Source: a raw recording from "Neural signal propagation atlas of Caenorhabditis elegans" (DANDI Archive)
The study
The authors activate single head neurons of C. elegans one at a time with a cell-sized two-photon spot, usually about every 30 s, while imaging calcium across the head, to measure how activity propagates between neurons and compare this with the anatomical wiring.

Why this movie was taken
It is an excerpt of one of many recordings collected to build the atlas, not chosen for what it shows; it may be uneventful. The animal is an immobilized but awake young adult, wild-type background (strain AML462), expressing nuclear GCaMP6s (brighter with more calcium) and the light-activated actuator GUR-3/PRDX-2 throughout its neurons. Left: fluorescence. Right: dF/F against the first 7 s, orange up, blue down, saturating at ±75%, each frame averaged with the one before. A ring marks the laser's aim from 3 s before a pulse, red during it. Pulses: 7.3–7.8 s (30% from left, 70% from top of each panel) and 38.1–38.6 s (44%, 73%); both targets are unidentified neurons. Spinning-disk confocal, 2 volumes/s, 119 frames, 0–58.99 s; each frame is a maximum projection of about 25 planes, so depth is lost and nuclei overlap. No motion or bleaching correction: movement gives paired orange and blue edges. A flash only during a pulse can be laser artefact. Scale and orientation are not recorded.

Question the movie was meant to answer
Does calcium change at the targeted site or in other neurons around each pulse, and if so where, when and in which direction?

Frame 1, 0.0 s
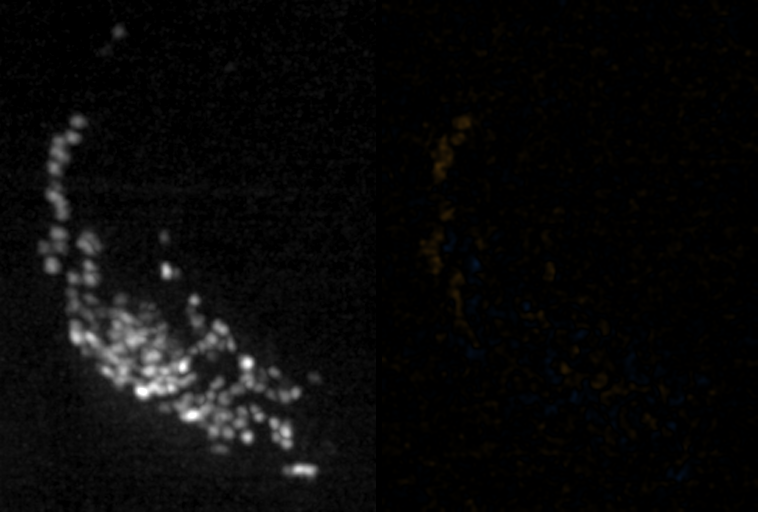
The recording covers much of the worm's head nervous system, with each spot a neuron's nucleus filled with GCaMP6s. The dense mass is the head ganglia, whose neurons send processes into the nerve ring, the main neuropil, which is unlabelled here. The single-file chain leading away is probably the ventral nerve cord with its motor neurons, which would put the nose toward the opposite end of the mass.

Most C. elegans neurons signal with graded voltage changes. Depolarization opens voltage-gated calcium channels, and the calcium drives transmitter and neuropeptide release, while gap junctions pass current directly. Nuclear GCaMP follows this activity slightly late and smoothed. The laser will activate GUR-3/PRDX-2 in one neuron, which should depolarize it and raise its calcium. Neurons downstream may then rise, fall or stay silent, according to the sign and strength of their connections.

At present the network is near its resting baseline, before any pulse. Nuclei differ in brightness, but this partly reflects reporter level and overlap in the projection, so it does not rank their activity. The dF/F is only faint mottling. The chain's weak rise is flanked in places by a fall, more likely slight displacement than coordinated motor neuron firing, though slow spontaneous activity remains possible.

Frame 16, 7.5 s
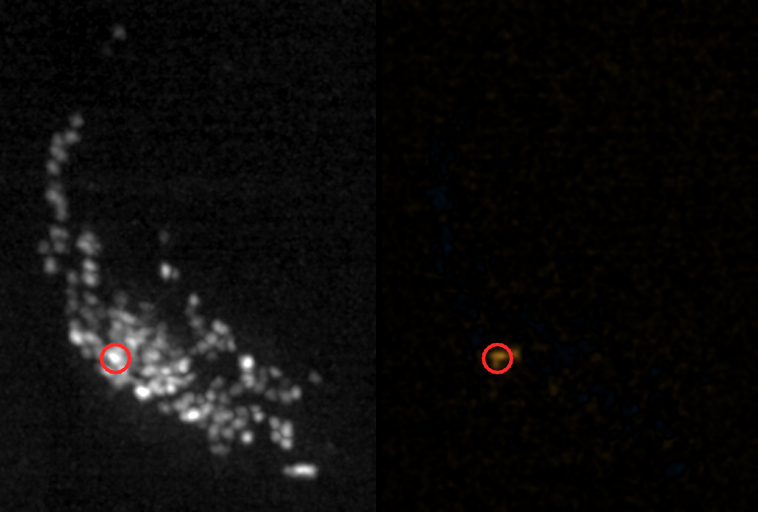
The laser is now on one neuron in the part of the ganglia nearest the cord, and fluorescence at its nucleus has jumped. In this actuator, light is thought to produce hydrogen peroxide, which PRDX-2 and GUR-3 convert into a depolarizing current that should bring in calcium. That may have begun, but the jump cannot yet be credited to it: nuclear GCaMP6s usually climbs over a second or more, while the pulse itself can excite fluorescence directly. The signal also spills onto the adjacent cell, and a faint rise covers even cell-free areas, which favours a light contribution. A rise that outlasts the pulse would point to calcium.

No other neuron responds clearly yet. Before the pulse, the chain alternated between weak rises and falls within about a second, often together with the isolated pair of nuclei. This is too fast and reversible for slow GCaMP6s transients, and strengthens the reading of small movements.

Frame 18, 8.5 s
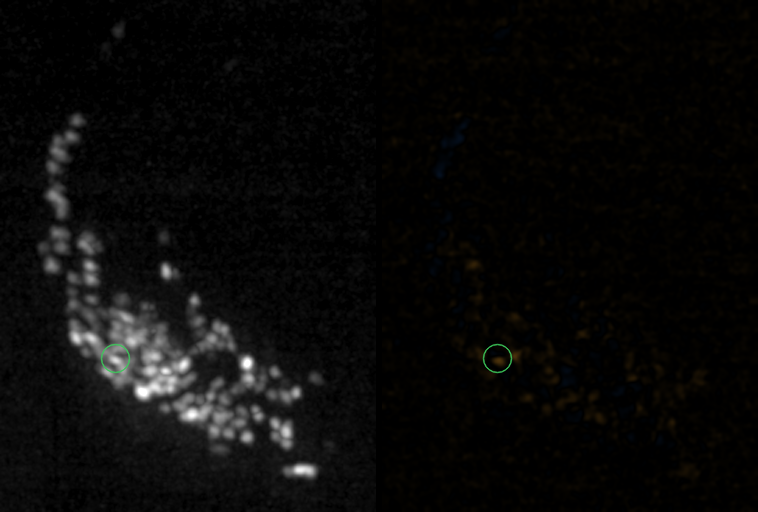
A dim neuron immediately beside the target, on the side away from the cord, is probably already raising its calcium. Its fluorescence flashed with the pulse but did not fall back: it is still about 50% above baseline at 8.5 s, when the laser is off and the flash has left the averaging. At the target itself the signal fell from about 80% above baseline to 20-30% within one volume. GCaMP6s releases calcium too slowly for such a drop, so most of that jump was the laser exciting fluorescence directly, and only a small rise in the nucleus's lower part may be calcium.

Because the pulse visibly lit the neighbour too, stray light acting on its own GUR-3/PRDX-2 is as likely as a fast connection from the target.

Across the ganglia, weak rises now sit beside weak falls, and the cord's brief dip is already fading. This mixed pattern fits slight tissue displacement better than activity spreading synaptically, so no distant neuron can yet be called responsive.

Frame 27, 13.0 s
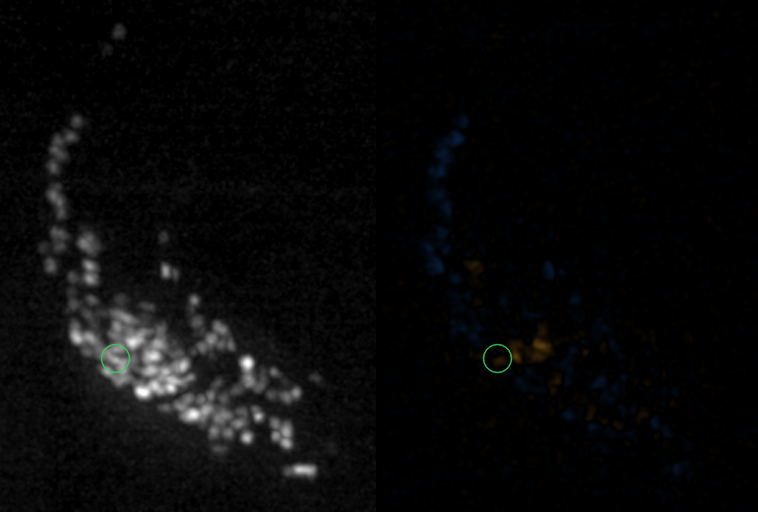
Calcium activity is probably spreading from the target site: a small group of neurons just beyond it, deeper in the ganglia, is now raising its calcium. Their GCaMP6s signal emerges around 11-11.5 s, nearly 4 s after the pulse, and is still up at 13.0 s. Meanwhile the cord swings from a weak fall to a rise and back to a fall, as displacement or a focus shift would make it do. Because the group stays up through that reversal, movement alone explains it poorly.

The dim neuron beside the target has held a steady rise of about 50-60% ever since the pulse, and the target's lower part keeps a smaller, fluctuating one. The target site therefore responded before the group.

That order allows excitation of the group by the target or its neighbour through synapses, gap junctions or neuropeptides. It does not prove it: C. elegans neurons connect mainly in the nerve ring, so being close does not make them partners, stray light could have activated more than one cell, and after one pulse spontaneous activity remains possible. The scattered weak falls elsewhere are not convincing inhibition.

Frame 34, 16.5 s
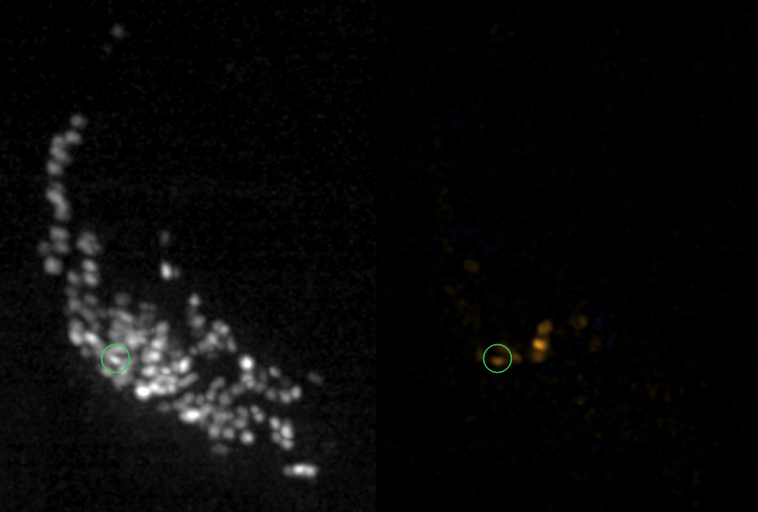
Calcium is now very probably climbing in the group beyond the target and, more slowly, in the nucleus nearest the laser's aim. Since 13.0 s the group's diffuse signal has resolved into separate nuclei, one clearly strongest by 15.5-16.5 s at about 85% above baseline. The nucleus in the target's lower part has doubled its rise, from about 20% to 45%. Both persist while the cord flips between weak falls and rises, and neither has a matching dark edge, so displacement explains them poorly.

The dim neuron beside the target is still about 60% up, 9 s after a half-second pulse. So the target site began responding first, although the group now outshines it. A small depolarization there could drive graded transmission to the group while barely raising the target's nuclear calcium. Alternatively, because every neuron carries the actuator, stray light or spreading peroxide may have activated the group directly, or it may be spontaneously active. A fainter rise farther into the ganglia since about 15 s remains tentative, and no neuron shows convincing inhibition.

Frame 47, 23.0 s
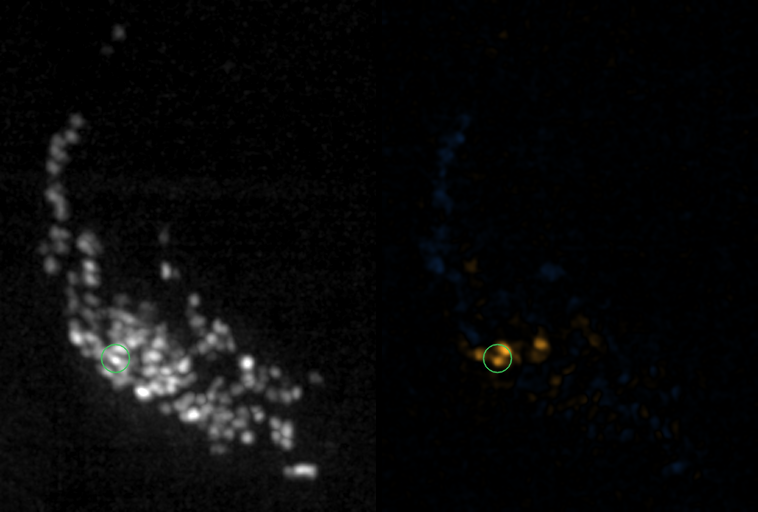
Calcium is now very probably high in several neurons at the target site, while the group deeper in the ganglia has passed its peak. The nucleus in the target's lower part stays up. A second, at the target's edge, has been rising since about 15-18 s and is the strongest by 23.0 s, and a neighbour on the cord side rises too. The dim neuron that responded first is now falling, from about 60% above baseline to below 40%. The group's leading neuron has dimmed since about 18.5 s. Its partner has lost most of its rise since about 17 s, and the rest appears and fades as the cord swings, so that remaining flicker is probably a focus shift.

The early responders thus decline together while the target and its other neighbours still build about 15 s after the pulse, so slow GCaMP6s kinetics alone cannot explain the sequence. Lingering peroxide acting on GUR-3, recurrent excitation or neuropeptides could each sustain the late rise; so could spontaneous activity. The later peak at the target does not argue against transmission to the group, because the target site began rising first. The cord's renewed weak fall resembles its earlier reversible swings, not convincing inhibition.

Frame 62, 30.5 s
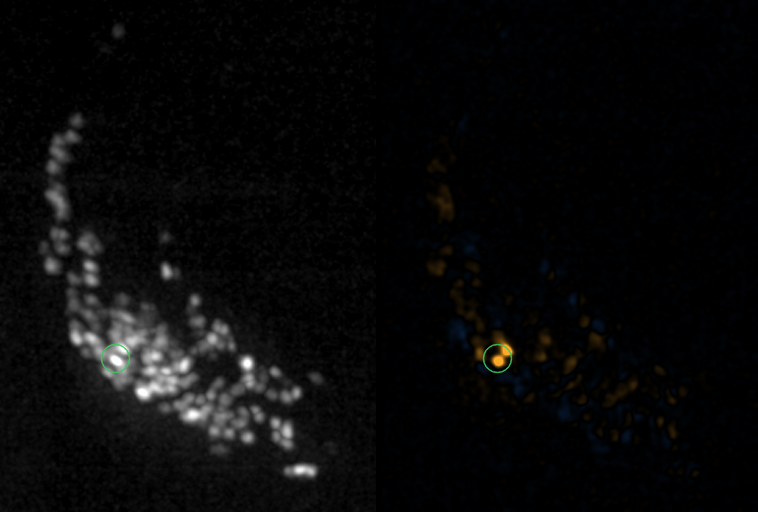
Calcium is high in the neurons at the target site, while the earlier responders have fallen most or all of the way to baseline: the group deeper in the ganglia, and the dim neuron beside the target. The nucleus nearest the laser's aim, the best candidate for the target itself, strengthens until about 27 s. Its signal then reaches the limit of the display, so whether its calcium still climbs cannot be seen; the single-volume dip at 25.0 s was a focus shift. The edge neighbour levelled off around 26 s at about twice its baseline fluorescence. Another neuron, just beyond the edge neighbour, joins late: it rises within about 3 s from 23.5 s, peaks at 26-27 s at about 45% and is already fading. The cord-side neighbour flickers with the cord's swings but is still slowly rising beneath them.

A rise lasting 23 s after a half-second pulse needs continuing calcium entry. Lingering peroxide signalling through GUR-3 could provide it, or a self-sustaining depolarization, since C. elegans RMD neurons can be bistable (PMC6401061); spontaneous activity could too. The group's decline while the target stays high argues against steady excitatory drive from target to group, unless that transmission adapts. Weak rises farther into the ganglia flicker and remain unconvincing.

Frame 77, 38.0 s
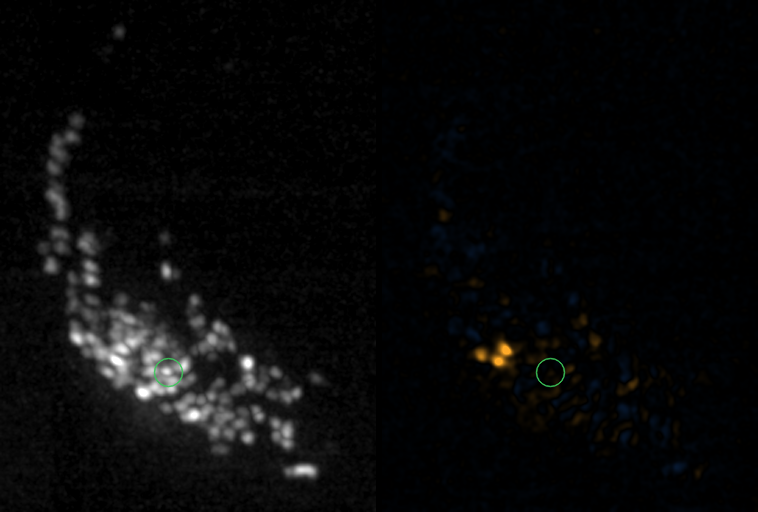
Three neurons at the first target site now hold raised calcium. The edge neighbour has stayed level, about 105% above baseline, since 26 s, so its calcium entry and removal are balanced. The presumed target stays at least as bright as the display can show, so it is high but a true plateau cannot be claimed for it. The cord-side neighbour is still rising: it weakens when the cord's signal rises, as at 34.0 s, but keeps returning and is clear at 38.0 s, now nearly double its baseline. Focus shifts modulate a real rise in this cell. The late neuron beyond the edge neighbour has lost most of its rise.

Activity this prolonged, 30 s after the pulse, fits sustained depolarization or lingering peroxide signalling better than a single decaying influx; spontaneous activity is not excluded. The activity stays local, with no steady rise or fall elsewhere large enough to separate from slow drift.

The laser is now aimed at a second neuron, deeper in the ganglia, which shows no clear calcium change before its pulse. The network it will perturb is no longer at its initial baseline, so responses must be judged against this ongoing activity.

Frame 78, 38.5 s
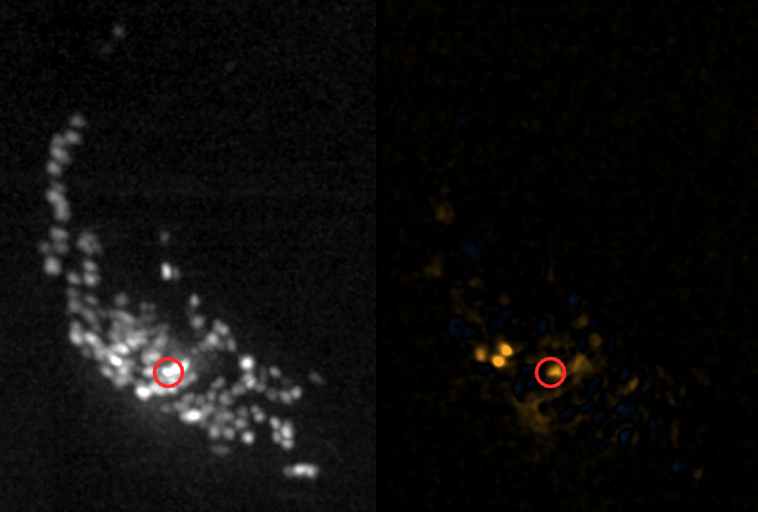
The second target neuron is now under the laser, and its fluorescence has jumped within a single volume, but this cannot yet be read as calcium. At the first pulse most of a similar flash at the target vanished when the light went off, so only what persists after this pulse will count. The signal is again not confined to nuclei: a diffuse haze fills tissue on both sides of the target, including a patch on its far side from the cord, where nuclear GCaMP6s alone would give discrete spots. Scattered or out-of-focus excitation explains this best. That light could also weakly engage GUR-3/PRDX-2 in neighbours, so later local rises would not by themselves show synaptic transmission.

The three active neurons at the first site keep their raised calcium essentially unchanged. Any effect of this pulse on them, excitatory or inhibitory, would need longer to appear, and no other neuron shows a distinct response yet.

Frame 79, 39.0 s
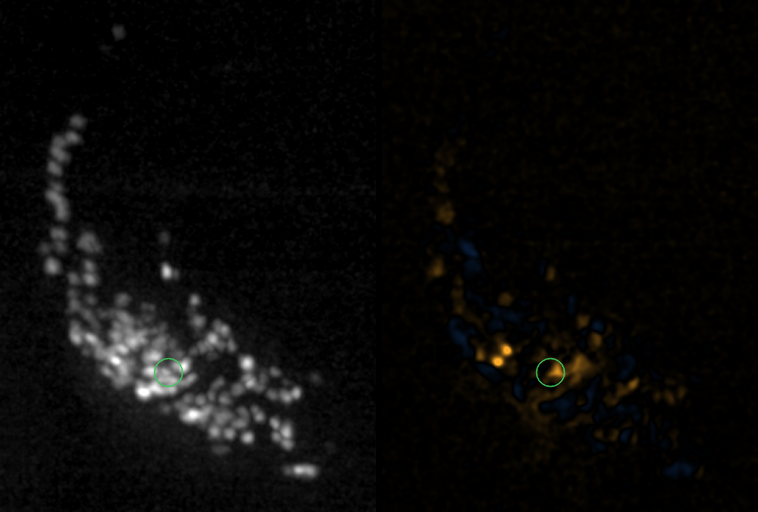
The second target has not yet shown a calcium response: its fluorescence collapsed within one volume of the light going off, and the separate nuclei at the site are visible again in the raw signal. As with the first pulse, GCaMP6s cannot release calcium that fast, so most of the flash was light directly exciting fluorescence. Unlike at the first site, no cell beside this target keeps a raised raw signal once the light is off. The rise still seen beside the target and in the haze around it is carried over by averaging with the pulse frame. A slower response, building over seconds as at the first target itself, is still possible.

The presumed first target and its edge neighbour keep their calcium high, so the new pulse has not visibly interrupted their sustained activity. Their cord-side neighbour looks weaker as the cord's signal rises, repeating its earlier focus-linked swings. Weak falls now border several ganglion cells next to weak rises, which fits slight displacement better than inhibition spreading from the target.

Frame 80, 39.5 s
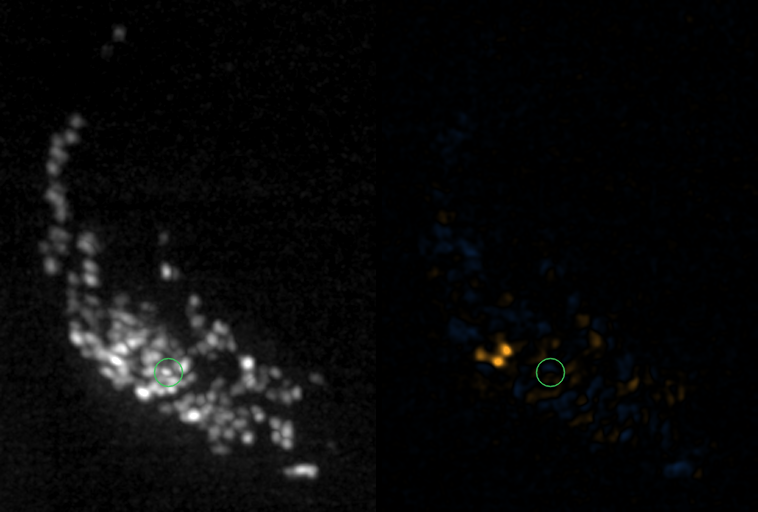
The second target neuron remains near its baseline about a second after its pulse, with no calcium rise yet. The excess signal beside it and the haze around it have gone now that the average no longer includes the pulse, confirming that they were laser-excited fluorescence. The tissue on the target's outer side, where the flash was strongest, is instead about a tenth dimmer than before. A fall this abrupt, with no delay after the light, fits bleaching of the reporter better than inhibition. This does not mean that GUR-3/PRDX-2 failed to engage, since the first target itself took seconds to build a clear rise.

The three neurons at the first site keep their calcium raised. The presumed first target and its edge neighbour are steady, while the cord-side neighbour strengthens again just as the cord turns from a weak rise to a weak fall. That opposite swing repeats the earlier pattern, so a focus shift explains it better than excitation by the second pulse. Sustained local activity has therefore outlasted the new stimulus so far, and no downstream response is identifiable.

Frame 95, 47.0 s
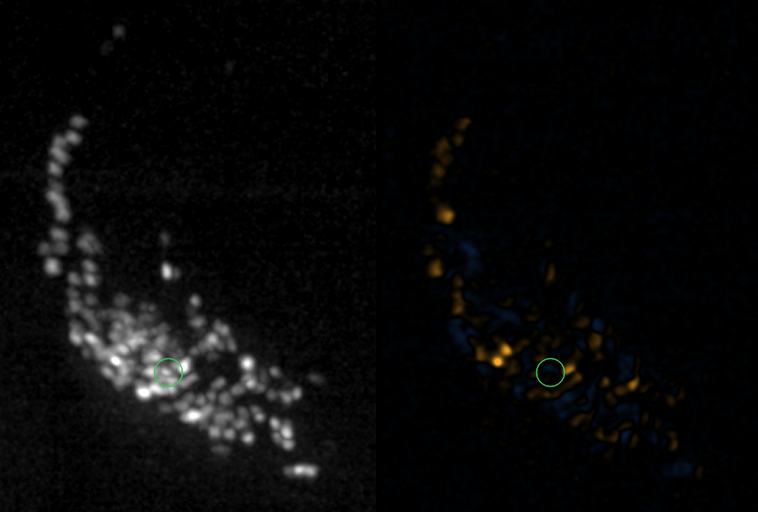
The second target has still not clearly raised its calcium about 9 s after its pulse. At the first site one cell responded within a second and others within 4 s, so a comparable response now looks unlikely. The rise on the second target's side away from the first site appears at 43.0 s, fades by 44.5 s and returns at 47.0 s. It follows the cord, which falls at 42.0 s, rises at 43.0 s, falls again by 46.0 s and rises at 47.0 s. The tissue is probably shifting through focus, perhaps with small muscle contractions; GCaMP6s would smooth such rapid alternation in motor neurons. The actuator may have depolarized this neuron too weakly to lift nuclear calcium, or missed it.

At the first site, the presumed target stays at the display's limit. Its edge neighbour is dimmer at 47.0 s, about 110% above baseline against about 160% at the cord's previous rise at 44.5 s. Similar focus makes a real decline possible, though it was bright a second earlier. No downstream excitation or inhibition from the second pulse is identifiable.

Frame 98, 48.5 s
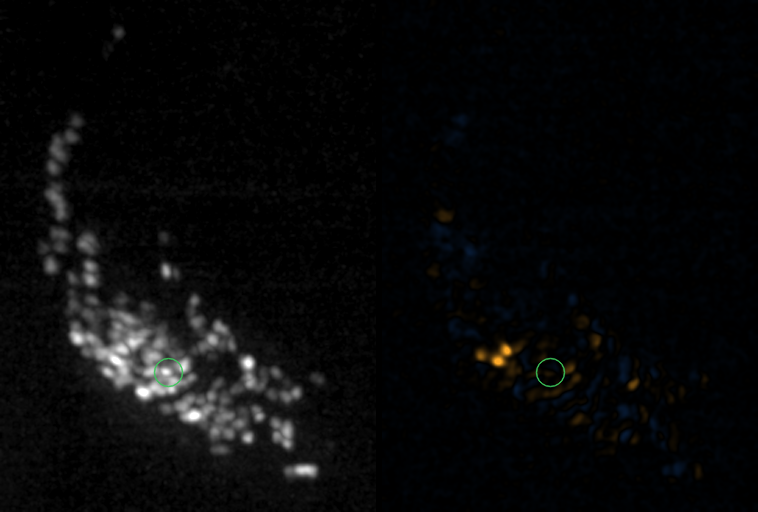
The three neurons at the first site are still holding raised calcium, about 41 s after their pulse and 10 s after the second. The edge neighbour, dimmer at 47.0 s, is bright again, but beneath its fluctuations it is lower on average than at 40-45 s, so a slow decline is probably under way. The cord-side neighbour also becomes distinct by 48.5 s, while the cord passes from a weak rise through baseline to a weak fall. This opposite swing has recurred often enough that focus shifts, rather than bursts of calcium entry, probably set its moment-to-moment brightness. The edge neighbour follows the cord much less closely.

The persistence still fits a self-sustaining depolarization or lingering peroxide signalling, with spontaneous activity possible; the frames cannot separate these.

The second target's nucleus has been slightly brighter since about 48 s, too briefly to judge, and the rise on its far side has weakened with the cord's, again favouring displacement. Its pulse has neither visibly recruited neurons nor silenced the active ones.

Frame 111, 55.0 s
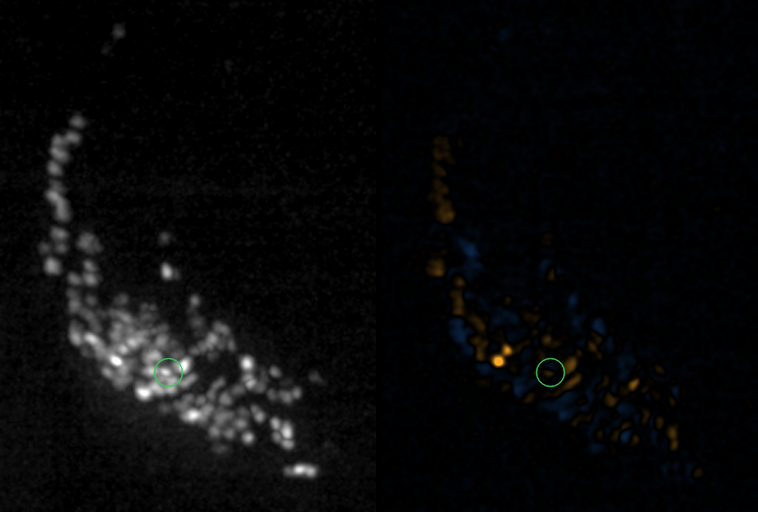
The presumed first target is still holding high calcium, nearly 48 s after its pulse and 17 s after the second. Its GCaMP6s signal stays at the limit of the display, so its apparent constancy shows only that it remains about double its baseline or more; a slow change above that would be hidden. Such persistence still needs continuing calcium entry, whether from prolonged depolarization, lingering peroxide signalling or spontaneous activity.

Its two neighbours are losing calcium. The edge neighbour's signal, averaged over the tissue's swings, falls from about 85% above baseline at 48.5 s to 60% at 55.0 s, and the cord-side one from nearly 80% to 55%. Focus shifts add to this: at 55.0 s the cord rises along its length with falls in adjacent cells, and the cord-side neighbour merges into a faint strip continuous with the chain. That pairing suggests tissue moving through focus more than motor neurons firing together.

The second target's nucleus has been about 20% brighter on average since 48 s, more than 9 s after its pulse, while the nucleus toward the first site is not. A weak, late calcium rise is possible, but slow changes of similar size occur in other nuclei far from either site, so drift could explain it.

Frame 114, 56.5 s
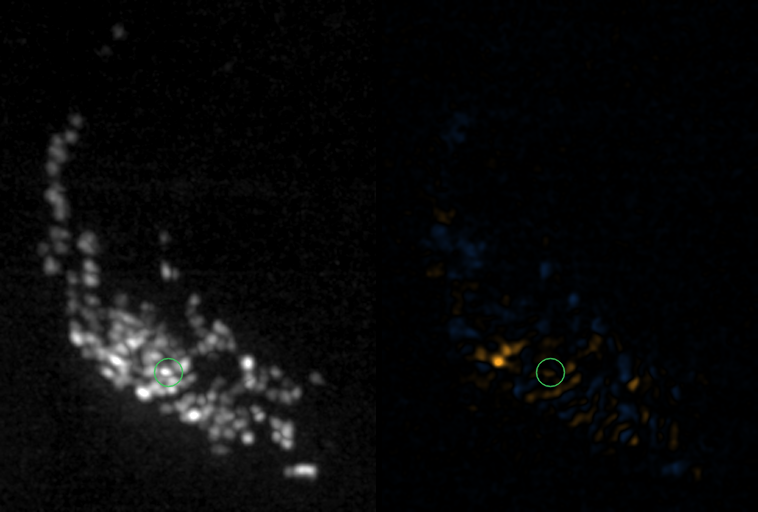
The presumed first target still holds raised calcium about 49 s after its pulse, but its signal weakens slightly from 56.0 s and its nucleus looks more elongated. Because this coincides with the cord passing from a weak rise to near baseline or a weak fall, a focus shift is likelier than declining calcium.

The cord-side neighbour separates again from the strip that joined it to the chain, repeating its opposite swing. The edge neighbour continues its slow decline and is now near half of its level at 35-40 s, whichever way the cord is swinging. A weak rise spreads from it deeper into the ganglia by 56.5 s. That could be calcium rising in another neuron, but it is too brief to distinguish from nuclei shifting into view.

The second target's nucleus alternates between brighter and dimmer in successive volumes, faster than GCaMP6s could follow calcium down, so movement drives the flicker. Its average remains about 20% above its level before the pulse, which is no larger than slow drifts elsewhere. It remains without a convincing response 18 s after its pulse.

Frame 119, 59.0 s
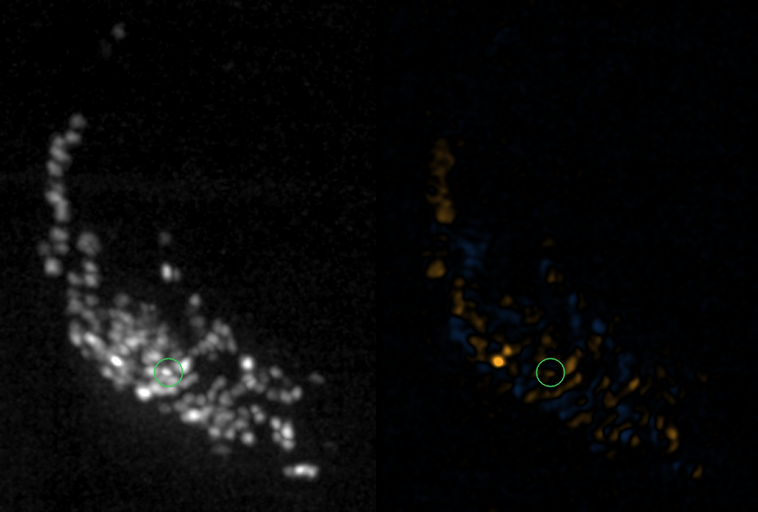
The presumed first target still holds high calcium about 51 s after its pulse, and its nucleus is compact and bright again by 58.5-59.0 s. The slight weakening near 56 s was therefore probably displacement, and calcium entry must still be replacing what this neuron removes. The cord passes from a weak fall at 58.0 s to a rise at 59.0 s. As it does, the cord-side neighbour merges back into the faint strip toward the chain, and the weak rise deeper than the edge neighbour fades. That deeper rise was thus more likely nuclei shifting through focus than a newly recruited neuron. The edge neighbour has fallen to about half its earlier level, so adjacent cells are recovering while the target is not seen to.

The second target keeps only a small, flickering excess of about 20%, no convincing response. Overall, the first pulse was followed by a local sequence: one dim neighbour within a second, the deeper group from about 11 s, then a slow and lasting rise at the target and its other neighbours. The second was followed by nothing comparable. With one pulse per site, direct activation, local transmission and spontaneous activity cannot be separated, and no inhibition is demonstrated.

